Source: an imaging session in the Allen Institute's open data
# Primary visual cortex in a mouse that started work 36 minutes late

For 36 minutes this mouse ran on its wheel and ignored its task. Pictures flashed in front of it, and it could earn water by licking whenever the picture changed. It reported 1 change out of 203. Then, over about two minutes, it started to work, and it reported 83 of the remaining 115. The same neurons in primary visual cortex therefore saw the same pictures first in an idle animal and then in a working one.

Their responses to the pictures depended surprisingly little on that switch. They depended far more on whether the legs were moving and on exactly where the eye was pointing. One neuron went from silence to a nearly unfailing response when the eye turned by a few degrees. And the busiest neurons in this patch of cortex did their firing in the grey gaps between pictures.

## The circuit and the experiment

The cells are excitatory neurons 175 micrometres below the surface of primary visual cortex, in the upper part of layer 2/3. Such cells combine input from layer 4, from their neighbours and from other cortical areas, and pass the result on to higher visual areas. Local inhibitory cells set how easily they fire. Two kinds matter here: somatostatin cells, which inhibit the excitatory cells, and VIP cells, which inhibit the somatostatin cells. Neither kind was recorded, so every statement about them is borrowed or guessed.

The mouse was a six-month-old female whose excitatory neurons made the calcium indicator GCaMP6f. A two-photon microscope followed 39 cells, those bright or active enough to stand out in a field about 0.4 millimetres across, 31 times a second. Each of eight natural pictures appeared for 250 milliseconds, followed by 500 milliseconds of grey, and repeated until another took its place. Occasionally a flash was left out. Five free rewards came in the first minute. Licking too early postponed the change, which happened about 100 times once the mouse was working. The mouse had trained on other pictures, and this was its third session with these. Five minutes of grey preceded the hour-long task. Five more followed it, and then ten showings of a short film.

Signals below are percentage increases in a cell's fluorescence, net of the glow from the surrounding mesh of axons and dendrites, the neuropil. The field was dim, so these percentages understate the true changes. Eye angles are rough estimates from the size of the eye on camera, and may be too small. All measurements come from this one session.

## Half the responsive cells fire after the picture has gone

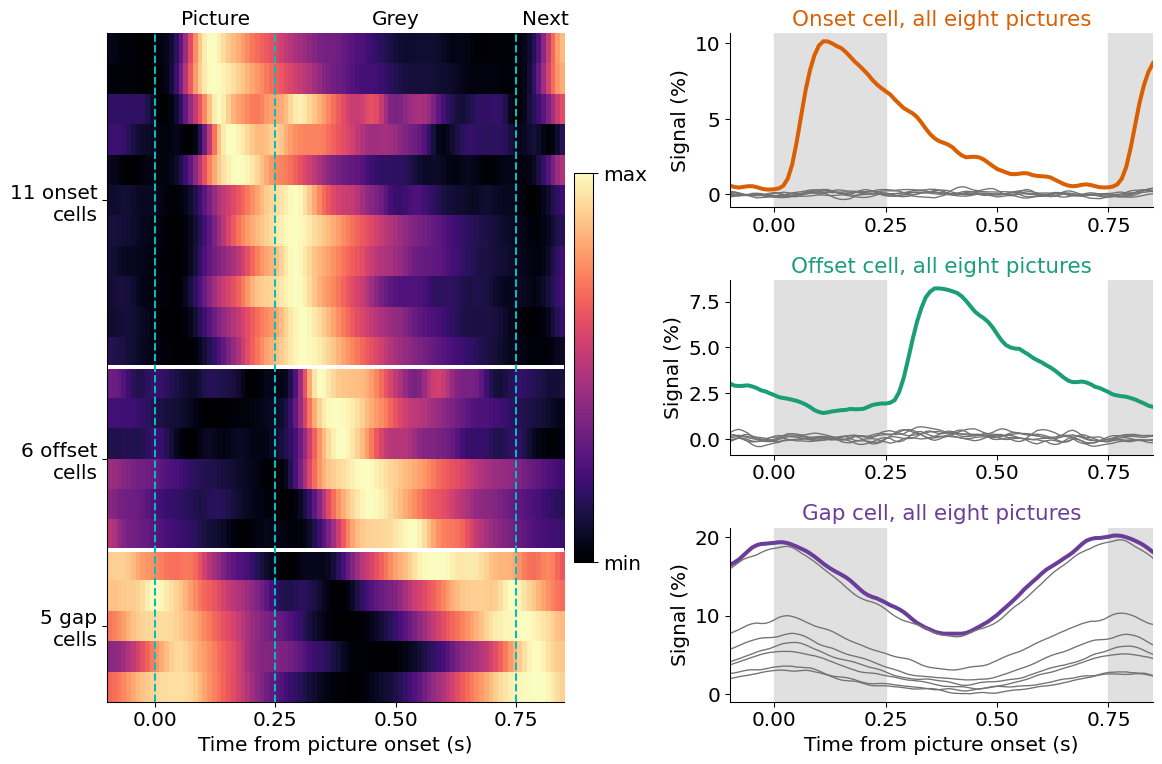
Twenty-two of the 39 cells followed the flashes reliably, keeping the same timing on separate sets of trials. The left panel shows each with its best picture. They fall into three groups that between them cover the whole cycle.

Eleven onset cells responded while the picture was on, reaching half their peak a median of 130 milliseconds after it appeared (range 60 to 175). Six offset cells waited for it to vanish and reached half their peak 65 milliseconds later (range 55 to 125). None of the six had a clear onset response. Five gap cells were pushed down by the picture and climbed slowly through the grey. They reached half height about 350 milliseconds after the picture ended, and four of them were at their peak as the next one arrived.

Offset cells were nearly as choosy as onset cells. In 15 of these 17 cells, only one picture evoked more than half the best response, and the runner-up typically gave 12% of it. An offset cell thus signals that one particular picture has just disappeared. The six offset and five gap cells together identified the preceding picture on 53% of held-out flashes, where chance is 12.5%. After the first flash of a new picture, with no help from calcium left by earlier showings, they managed 38%.

Selective onset responses and occasional offset responses are known in this task (Garrett and colleagues, eLife, 2020). A likely mechanism for the offset cells is simple. When a picture gives way to grey, its dark patches brighten and its bright patches darken, so the retina receives the picture's negative as a change. A cell tuned to that reversed pattern would fire then. Rebound from picture-specific inhibition would look much the same, and this recording cannot separate the two.

## Five cells dominate the blank screen

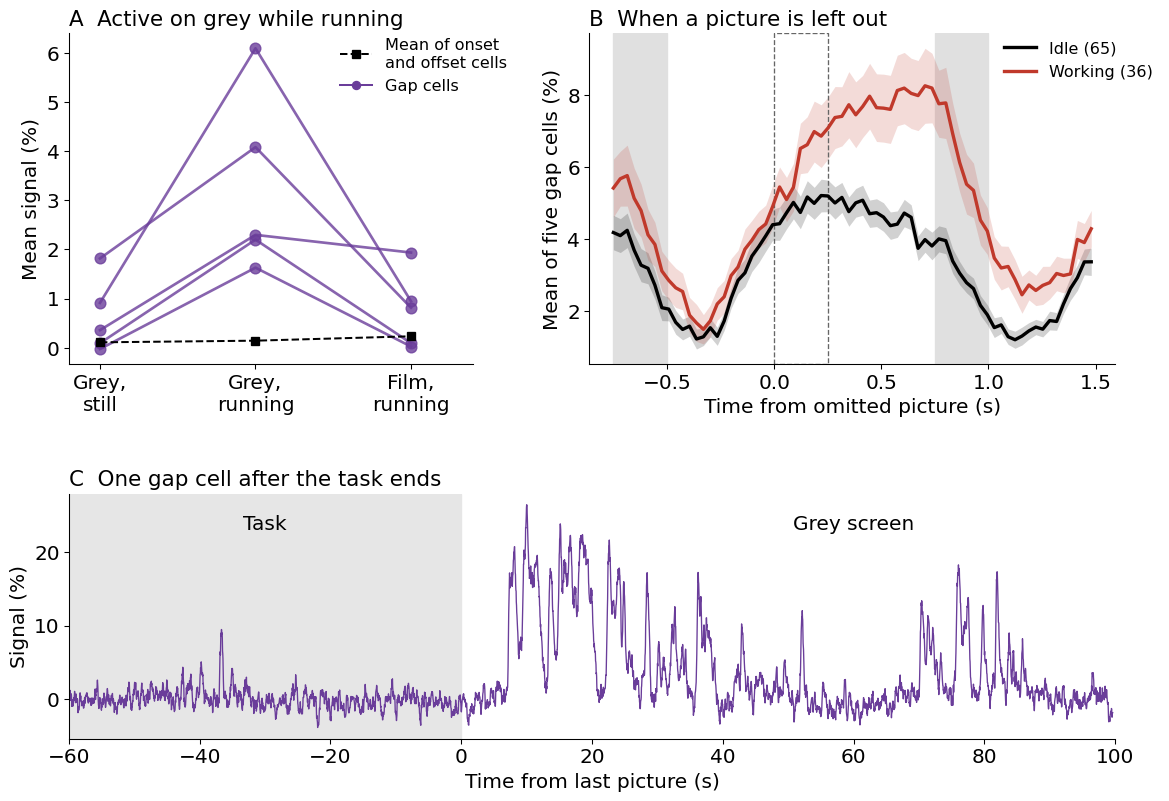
Cells that climb until the next picture arrives look as if they anticipate it. But the gap cells were also the five most active cells on the long grey screens, when no picture was due. There they produced 85% of the summed calcium events of all 39 cells. Even during the task they produced 56%, most of it from two cells.

They were most active when a blank screen coincided with running (panel A). On grey, their mean signal was 3.3% while the mouse ran and 0.6% while it stood. The film, which leaves no gaps, cut the running activity of four of them by 80% or more. The fifth kept its average up by responding to one scene. Much of the climb between flashes is therefore probably recovery from suppression, with no need for a clock.

Recovery is not the whole account, because the height of the climb depended on which picture had just been shown. It varied about sevenfold and ninefold across pictures in the two strongest cells. After its best picture, the most active cell peaked at 20%, or about 25% during running. Even averaged over the whole cycle it gave 16% in the running mouse, far above its 6% on steady grey. These preferences held from the idle period to the working period (correlations of about 0.9 in four cells and 0.5 in the fifth), and in four cells they were evident in the very first gap after a new picture. The gap cells carry an after-effect of what was seen, perhaps a rebound or a neural afterimage.

One of them also produced a long burst (panel C). Seven seconds after the last picture of the task, with the eye steady and the mouse already running, it broke into about half a minute of intense activity. Its best 30-second average was 9.8%, against 4.3% in the task and 0.8% on the opening grey screen. Only weaker bouts followed. It could be release from suppression that had built up over the hour, but a single burst cannot be tied firmly to the end of the task.

Other work suggests a circuit. Layer 2/3 holds more excitatory cells that prefer low contrast than deeper layers do, and running boosts their responses. High contrast recruits somatostatin cells and suppresses VIP cells (Millman and colleagues, eLife, 2020). Gap cells may be the excitatory cells most exposed to that seesaw, released when the mouse runs on a blank screen and inhibited when a picture appears. Most VIP cells ramp between flashes of familiar pictures, although new pictures drive them instead (Garrett and colleagues), and it is unknown which way they behaved in this third session. That study found only about 1% of excitatory cells suppressed by pictures. Here, by a different criterion, it was 5 of 39, and they supplied most of the measured activity.

## A missing picture drew more activity late in the session

When a flash was left out, which happened 177 times, onset cells and offset cells stayed quiet. They did not replay the expected picture. All five gap cells stayed high at the moment when a picture would normally have pushed them down. That alone requires no sense of surprise, since the suppression simply failed to arrive.

What happened next differed between the two parts of the session (panel B above). In the idle but running mouse, the gap cells ended the empty cycle where they began it, going from 4.2% to 4.1%. In the working, running mouse they kept climbing, from 4.7% to 8.0%. All five cells shifted in this direction, but only two did so convincingly, and they supplied about 70% of the difference. Speed, eye position and the preceding picture did not account for it.

It is tempting to see a waiting signal here, perhaps relayed by VIP cells, that appears only when the mouse cares about the next picture. The evidence falls short of that. The difference could not be told apart from steady growth over the hour. The same two cells were also about four to six times more active on the closing grey screen than on the opening one, when the mouse was running but had no task. A slow rise in their excitability would explain both observations, and one of them is the cell that gave the long burst.

## A few degrees of gaze switch cells on and off

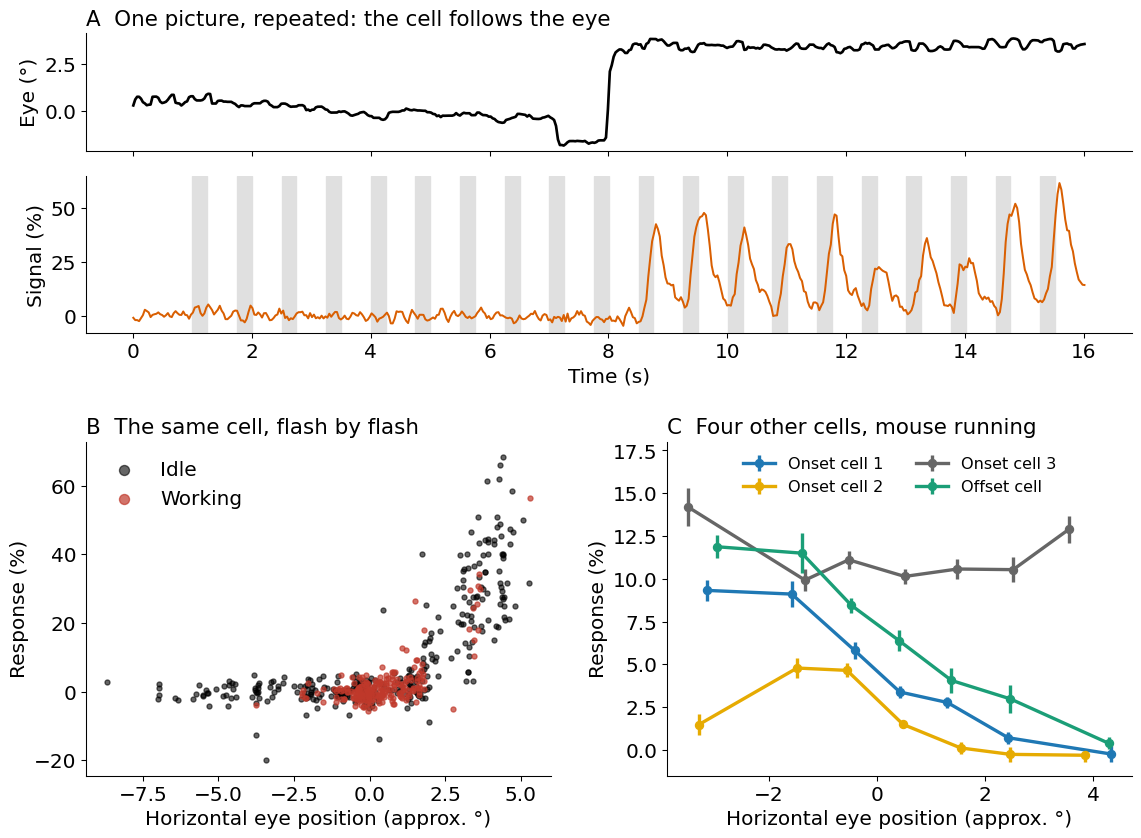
The most striking cell responded to just one picture, and on most showings it ignored that one too. Its apparent unreliability came almost entirely from the eye. With the eye more than about 2.5 degrees to one side of its usual position, the cell gave a large response, above 10%, on 96 of 102 flashes. With the eye less than 1 degree to that side, or anywhere on the other side, it did so on 1 of 355. Eye position alone predicted 76% of its flash-to-flash variance on held-out trials.

Panel A shows the switch within one run of identical flashes. The cell ignores ten, the eye jumps, and the cell answers the next ten. It was not simply reporting eye position, since at the same position it stayed silent for the other seven pictures and for grey.

Weaker forms of this dependence were common. Horizontal eye position affected 16 of the 22 responsive cells beyond any effect of running. In 11 it explained more than a further tenth of the variance. Cells preferred different positions (panel C), and one was active only within a window a few degrees wide. Another strong cell hardly cared, which shows that tolerance to displacement also exists in this layer. Across the 11 most sensitive cells, responses changed in the predicted direction straight after an eye jump (correlation 0.54). Slow drift cannot explain that, and eye position was almost unrelated to movement of the brain under the microscope.

Head-fixed mice are known to make spontaneous gaze shifts, coupled to attempts to turn the head (Zahler and colleagues, eLife, 2021). Each shift slides the picture across the retina. The probable mechanism here is that an edge or texture moves into or out of a cell's receptive field, and the firing threshold turns that modest change of input into an all-or-none output. A cell's preferred picture is then really a preferred fragment in a particular place.

One result does not fit neatly. One gap cell followed eye position even on the blank screen, with a correlation of about 0.5 during running in both grey periods. It might see the edge of the monitor, or it might receive a nonvisual signal about the eye or the attempted head turn.

## Running triples the responses

When the mouse stood still, the median cell gave only 30% of the response it gave during running. Twenty of the 22 cells responded more during running, including cells of all three kinds. Onset cells roughly doubled their responses, and gap cells gained the most. The figure was 29% in the idle period with the eye near centre, so neither licking nor gaze explains it. Pupil size added essentially nothing once running and gaze were known, although pupil and running are too closely linked to rule out arousal as the common cause.

The gain mattered for what the cells could convey. One flash and its gap were enough to identify the picture from these 22 cells 87% of the time during running, or 75% for the first flash of a new picture. During standing the overall figure was about 59%, with a readout fitted to standing. Some of that loss reflects small calcium signals sinking into the noise of the recording.

Enhancement by running is a standard property of mouse visual cortex. It is often attributed to VIP cells lifting inhibition, although running can also excite the other inhibitory classes (Pakan and colleagues, eLife, 2016). It has an odd consequence in this task. After detecting a change, this mouse braked from about 29 centimetres per second to a halt within half a second in order to drink. Each success therefore put its visual cortex into the weaker state for the next few flashes.

## When work began, the eye steadied and the picture code barely changed

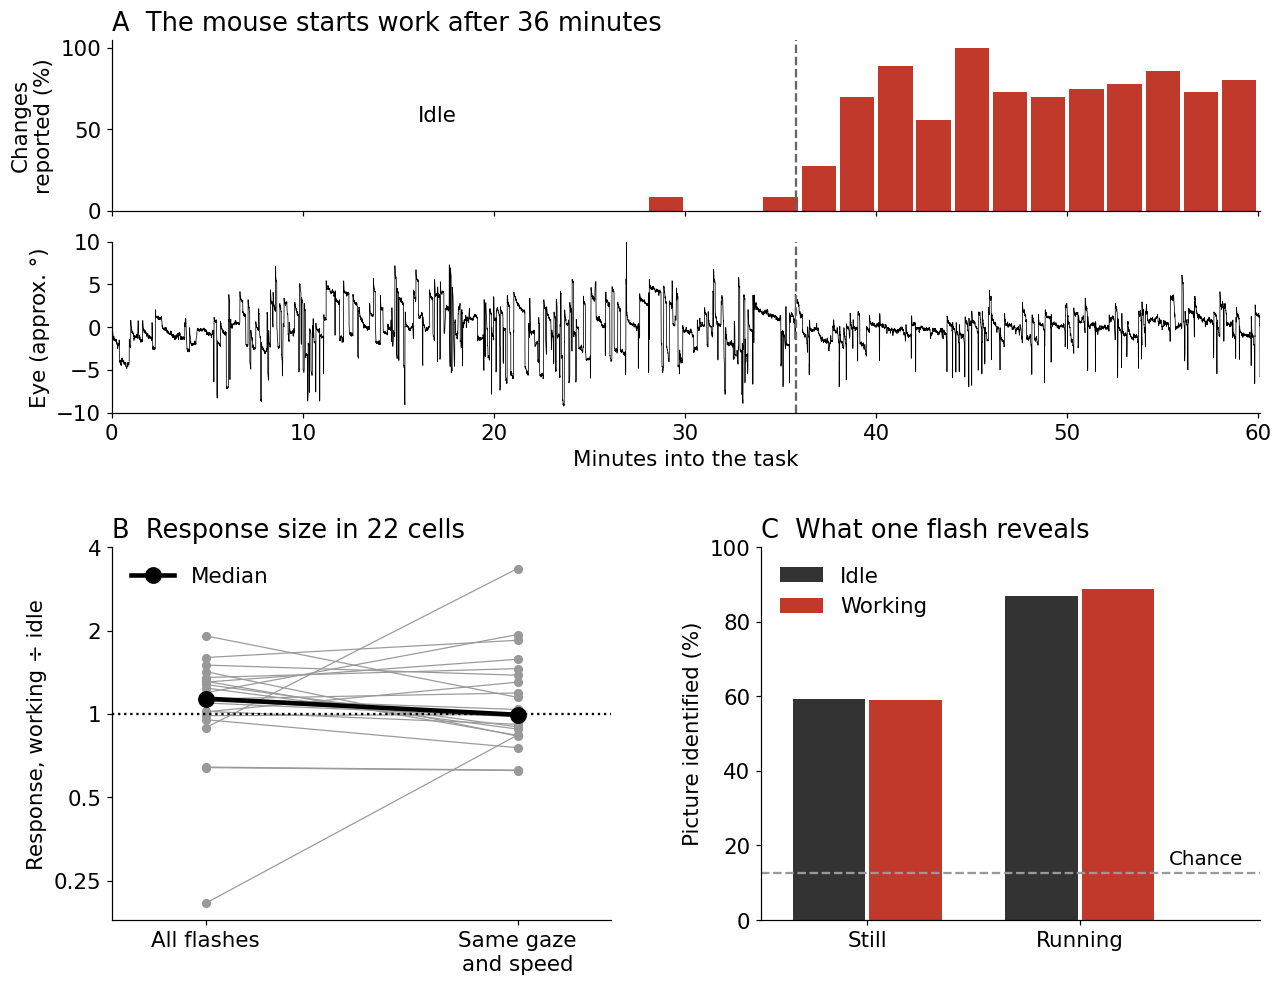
The idle mouse was not asleep. It ran during 74% of flashes, the same share as when working, though somewhat more slowly. Besides licking, a conspicuous change was in its gaze (panel A). The spread of horizontal eye position halved, from 2.7 to 1.3 degrees. The eye was more than 2 degrees off centre on 44% of idle flashes and 11% of working flashes. After the task the spread returned to 2.6 degrees. The eye was also steady in the first six minutes of the task, when the mouse ran almost without pause and earned nothing, so a steady eye does not guarantee work.

Taken at face value, the median cell responded about 15% more in the working mouse. At the same gaze and speed, and with no licking, the ratio was 1.0, with a 95% interval of about 0.9 to 1.2 (panel B). About half the cells went up and half went down. The gaze-gated cell shows how misleading the plain comparison can be. It lost 78% of its response when work began, as though the task had suppressed it. In fact the eye had largely stopped visiting the position it needed. On the 12 working flashes when the eye was there, the cell gave a large response to 11.

The picture could be read from the running mouse's cells on 86% of idle flashes and 89% of working flashes (panel C). With the eye near centre, both figures were about 90%. Most onset cells also tended to respond more to a changed picture than to a repeat. Allowing for gaze, speed and calcium left from the previous flash, the median ratio was about 1.4 when idle and 1.3 when working, though the 11 cells varied too much to fix its size. Recovery from adaptation is the likely cause of such a boost.

These cells thus carried usable information about the pictures throughout the half hour in which the mouse ignored them. The decision to act on it probably lay downstream. But the switch happened only once and is entangled with time. Between the two periods the pupil widened by 8% and several cells brightened by a tenth or more, perhaps as the focus drifted.

Not every response was constant, either. A few cells changed about twofold or more even at matched gaze and speed. The neuropil's tiny response to repeated flashes fell around the switch, from about 0.2% to 0.1%. Movement accounts for roughly 40% of that fall. The mouse checked its stride at every flash, by 6 centimetres per second when working against 2.6 when idle, and the brain shifted slightly with it. The remainder may reflect inputs or deeper cells' dendrites changing in ways that these cell bodies do not reveal, or blood flow altering this faint signal.

## Preferences are scattered, and running ties cells together

Nearby cells were no more alike in picture preference than distant ones, over separations of up to 390 micrometres (correlation with distance −0.02). The three kinds of cell were intermingled. This fits the familiar salt-and-pepper layout of mouse visual cortex, although so few cells could hide weak clustering.

Cells that preferred the same picture did fluctuate together from flash to flash, with a mean correlation of 0.11 across 22 pairs, typically 150 micrometres apart. Allowing for gaze and running reduced this to 0.04, and running alone accounted for nearly all of the drop. Gaze drew some pairs together and pushed others apart. For an offset cell and a gap cell only 16 micrometres apart, both mattered, and the correlation fell from 0.29 to zero. Much of what might pass for coupling between cells came from sharing one set of legs.

Finally, silence in the task did not mean that a cell was blind. Three cells that produced four or fewer detected events in the entire hour responded to particular moments of the film, one of them on eight of ten showings. They may need motion, or the eight pictures may never have put the right fragment in their receptive fields.

